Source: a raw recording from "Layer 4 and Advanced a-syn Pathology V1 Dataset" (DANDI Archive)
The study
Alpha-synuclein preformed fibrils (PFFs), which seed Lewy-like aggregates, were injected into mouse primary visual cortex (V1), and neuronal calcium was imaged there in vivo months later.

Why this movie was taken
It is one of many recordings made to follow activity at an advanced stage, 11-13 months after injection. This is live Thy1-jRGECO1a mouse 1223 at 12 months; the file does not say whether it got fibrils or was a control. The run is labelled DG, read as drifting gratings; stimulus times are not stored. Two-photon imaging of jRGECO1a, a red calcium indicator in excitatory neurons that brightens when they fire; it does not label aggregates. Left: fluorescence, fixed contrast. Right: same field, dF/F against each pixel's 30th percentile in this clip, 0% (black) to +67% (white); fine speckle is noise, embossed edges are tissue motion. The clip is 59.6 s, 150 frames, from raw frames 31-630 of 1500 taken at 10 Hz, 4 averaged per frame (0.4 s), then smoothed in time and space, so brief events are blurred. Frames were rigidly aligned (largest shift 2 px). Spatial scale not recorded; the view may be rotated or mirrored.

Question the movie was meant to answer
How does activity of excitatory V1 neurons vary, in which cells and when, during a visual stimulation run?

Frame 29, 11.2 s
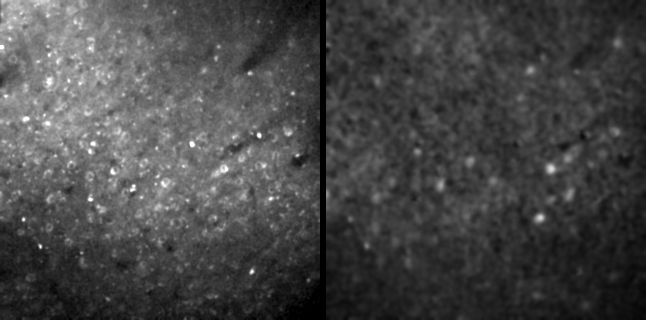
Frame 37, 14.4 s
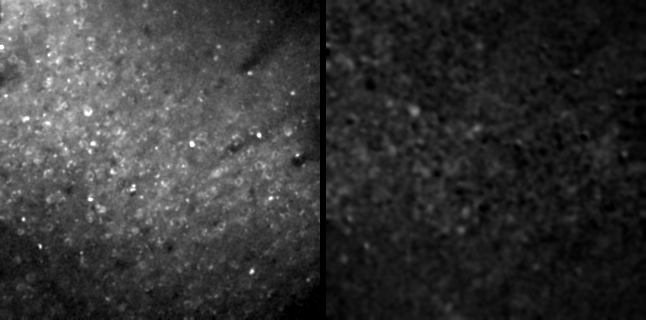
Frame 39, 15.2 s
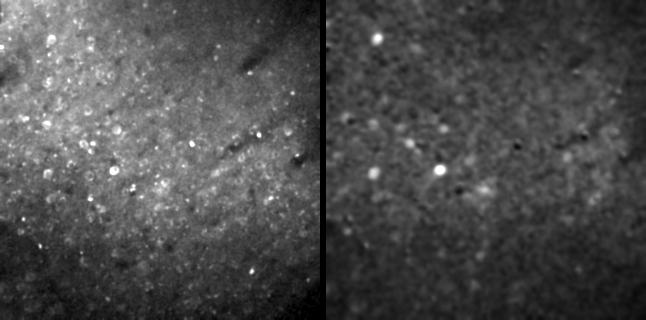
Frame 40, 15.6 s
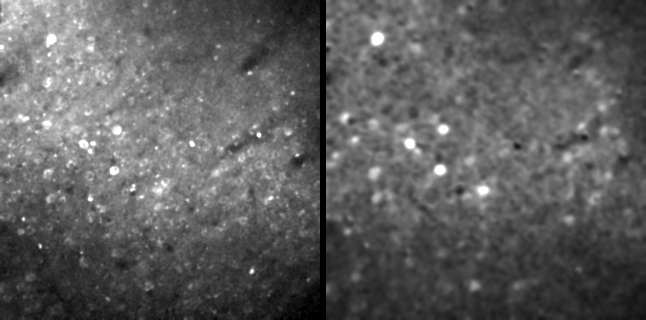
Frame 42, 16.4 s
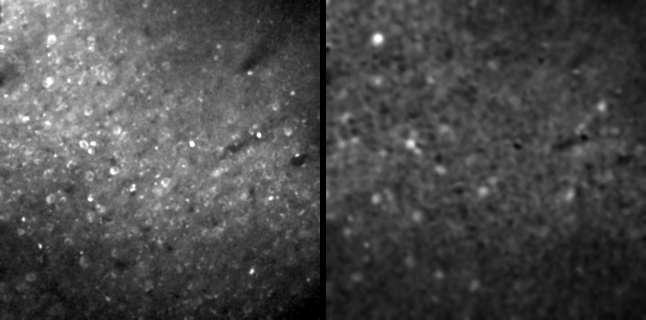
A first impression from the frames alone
A fixed-order sequence seems to repeat every 12 s: group A fires, then neuron B about 4 s later, three times. Seen: group A lights in almost the same spatial constellation at 10.0 and 22.0 s. At 34.0 s its lower-central member fires again at the same position, with the others weak or absent. Neuron B peaks at 14.0, 26.0 and 38.0 s (notes). Each B burst therefore comes about 4 s after A, and the pairs are 12 s apart. The notes treat A's recurrence and B's recurrence separately and do not link them. Inference: three 4 s stimulus slots could repeat in order, a shuffled list could do this by chance, or the cortex could replay an internal sequence. Against strict periodicity, part of group A also fires near 30 s, the lower-central cell also fires at 13.6-14.0 s together with B, and B's next burst is at 45.6 s rather than 50 s. The pattern was found after the fact.

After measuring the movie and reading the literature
Repeating cell order follows a four-second stimulus clock
A small group of visual neurons fires and another neuron fires about four seconds later in five of five cases within a minute, but they keep to a four-second beat seen across the field in all five visual-stimulation movies, so the order most likely reflects the order of the pictures shown and not a sequence made by the brain, although no stimulus record was available to prove it.

Untested first: no stimulus log is stored, only 60 of 150 s are in view, and no grey-screen run shows these cells. The cause is therefore inferred.

In primary visual cortex, a neuron fires when its preferred grating appears. If gratings come one after another on a timer, cells that prefer different gratings will fire in list order. Is the reported order, group A then neuron B, more than that?

The recurrence is there, but the description needs correcting. Core group A peaks at 10, 22, 30, 42 and 54 s; B at 14, 26, 32.8, 38, 45.6 and 58 s. At 34 s a single non-core cell fires. So 2 of the reader's 3 pairs hold, while B follows core A by about 4 s in 5 of 5 cases, once 1.2 s early. One of 6 B bursts has no A before it. Intervals are not a steady 12 s.

The 4 s delay is not special. B also follows A by 16 s in 4 of 4 testable cases, with higher correlation (0.72 against 0.62); the best lag overall has p=0.07. These tests are post hoc. A trigger from A to B would favour one lag; preferred slots in a list give several.

The strongest evidence is timing. The main 3-6 s rhythm is 3.98-4.00 s in 5 of 5 grating runs from three mice (one is above the 95th but not the 99th shuffle percentile), and is missing in the one spontaneous run. Brightness of the whole field shows it in 5 of 5 as well. That points to an outside clock, but also means part of the rhythm may be neuropil or stimulus light: in 16238614 active cells (33 of 200) hardly exceed quiet positions (30 of 200). In the main movie they do (94 against 42). The spontaneous control is weak for cells.

A 32 s cycle of eight slots is suggested, not shown. Five of 7 named cells repeat at 32 s (r 0.83-0.90), two do not. Only 27 of 200 cells in the field exceed 0.6, with p=0.033; three other grating runs give 0.030, 0.022 and 0.068, and one, from this same mouse, 0.77. A at 30 s and B at 38 s have no clear partner.

Frame averaging and smoothing cannot make a 4 s line, since the spontaneous run had the same processing; a 40-frame acquisition cycle is not excluded. Replay rests on one early B event. Fibril effects cannot be judged.

No paper of the dataset was found. The nearest opened work, PMC6448874, shows tuned V1 cells firing again on scheduled gratings, in random order. Nothing biological is left as new; the useful point is that the missing 4 s timing can be recovered from the recording.

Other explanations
1. Shuffled or longer list of 4 s stimuli, order A-B partly by chance (about 30%; still stimulus-timed). For: unmatched A at 30 s and B at 38 s; no 32 s repeat in 16238620; cells chosen after seeing the pattern; 15 of 39,800 ordered pairs pass r>0.62 at 4.0 s lag and 55 at 12.0 s. Against: 5 of 7 named cells repeat at 32 s.
2. Internally made or replayed sequence (about 3%). For: A-B order 5 of 5; one B event 1.2 s ahead of the beat. Against: field-wide 4 s clock in 5 of 5 grating runs; +16 s is as good as +4 s; 1 of 6 B bursts without A. The needed test, same cells under grey screen, could not be run.
3. A driving B directly (about 1%): 4 s is very long for that; B fires once without A.
4. Stimulus light leak or field-wide brightening giving the 4 s rhythm (possible part of the field-mean rhythm, about 30% that it contributes; about 3% that it explains A and B). For: whole-field mean has the rhythm and quiet positions carry it in main (42 of 200). Against as full cause: compact, alternating cell transients survive local subtraction. Even then the clock would be the stimulus.
5. Fibril pathology: not testable; treatment is not stored.

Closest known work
Nearest: PMC6448874 (opened, passages): mouse V1 calcium imaging, 8 grating directions x 5 repeats, 3 s grating plus 5 s gray, tuned cells fire again at each preferred direction. Same: recurring tuned responses on a stimulus schedule. Differs: random order in each repetition; here data hint at a repeated order with 4 s slots. Left as new: nothing biological.
PMC6181368 (opened, passages): Thy1-jRGECO1a mouse V1 cells, 8 grating directions, 5 trials; does not treat order between cells.
PMC10849505 (opened, passages): V1 layer 2/3 in a trained grating sequence of 250 ms elements, with structured activity in grey periods; has the training and omission tests lacking here.
PMC8376248 (opened, passages): V1 ensembles and seqNMF sequences in about 1 s windows.
PMC8643497 (opened, passages): fibril-seeded somatosensory cortex, more excitable and synchronous; not gratings in passages read.
PMC11785254 (opened, passages): fibril-seeded cortex hyperexcitability.
Not opened: PMC9789112, PMC4338011.

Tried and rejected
- Pooled event-time locking at 4 s in main is low (R=0.06) with a stronger 2.0 s value (0.21); event counts are spread over phases. Per-cell spectra were used instead. Phase coherence across cells was low too (0.09 main; 0.19-0.30 in the others).
- Slot test at automatically chosen phase in main: lag 8 p=0.067, lag 5 p=0.0005. All ten phases then differ; lag 3 and lag 5 are also raised at some phases. The later test with each cell's own phase gives lag 8 p=0.033, lag 5 p=0.04.
- Lags of 12 and 20 s are not used as evidence for a stimulus list: the spontaneous run also gives p=0.02 and 0.015 there, and z=3.2 at 12 s. Independent-cell z scores in a check are inflated; in 16238620 32 s gave -0.9.
- A common list order across mice: no consistent best shift, uninformative.
- Same-mouse registration failed.
- Positive control in the spontaneous run: transients injected in 30% of cells were not found even at 0.10 (ratio 1.14, best period 5.79 s); in all cells 0.06-0.10 were found (1.22-1.53, 3.96-3.98 s). A weak cell-level control.
- Could processing make it? Averaging 4 raw frames and 1-2-1 smoothing blur events by about one or two 0.4 s frames, and the 20 s running-median detrend cannot create a 4 s line; the spontaneous run processed the same way lacks it. But 4 s is exactly 40 raw frames (10 clip frames), so an acquisition cycle of 40 frames in grating runs only is not excluded. The excerpt (60 of 150 s) limits the 32 s test to 1.9 cycles, and fixed contrast clips the tallest peaks.

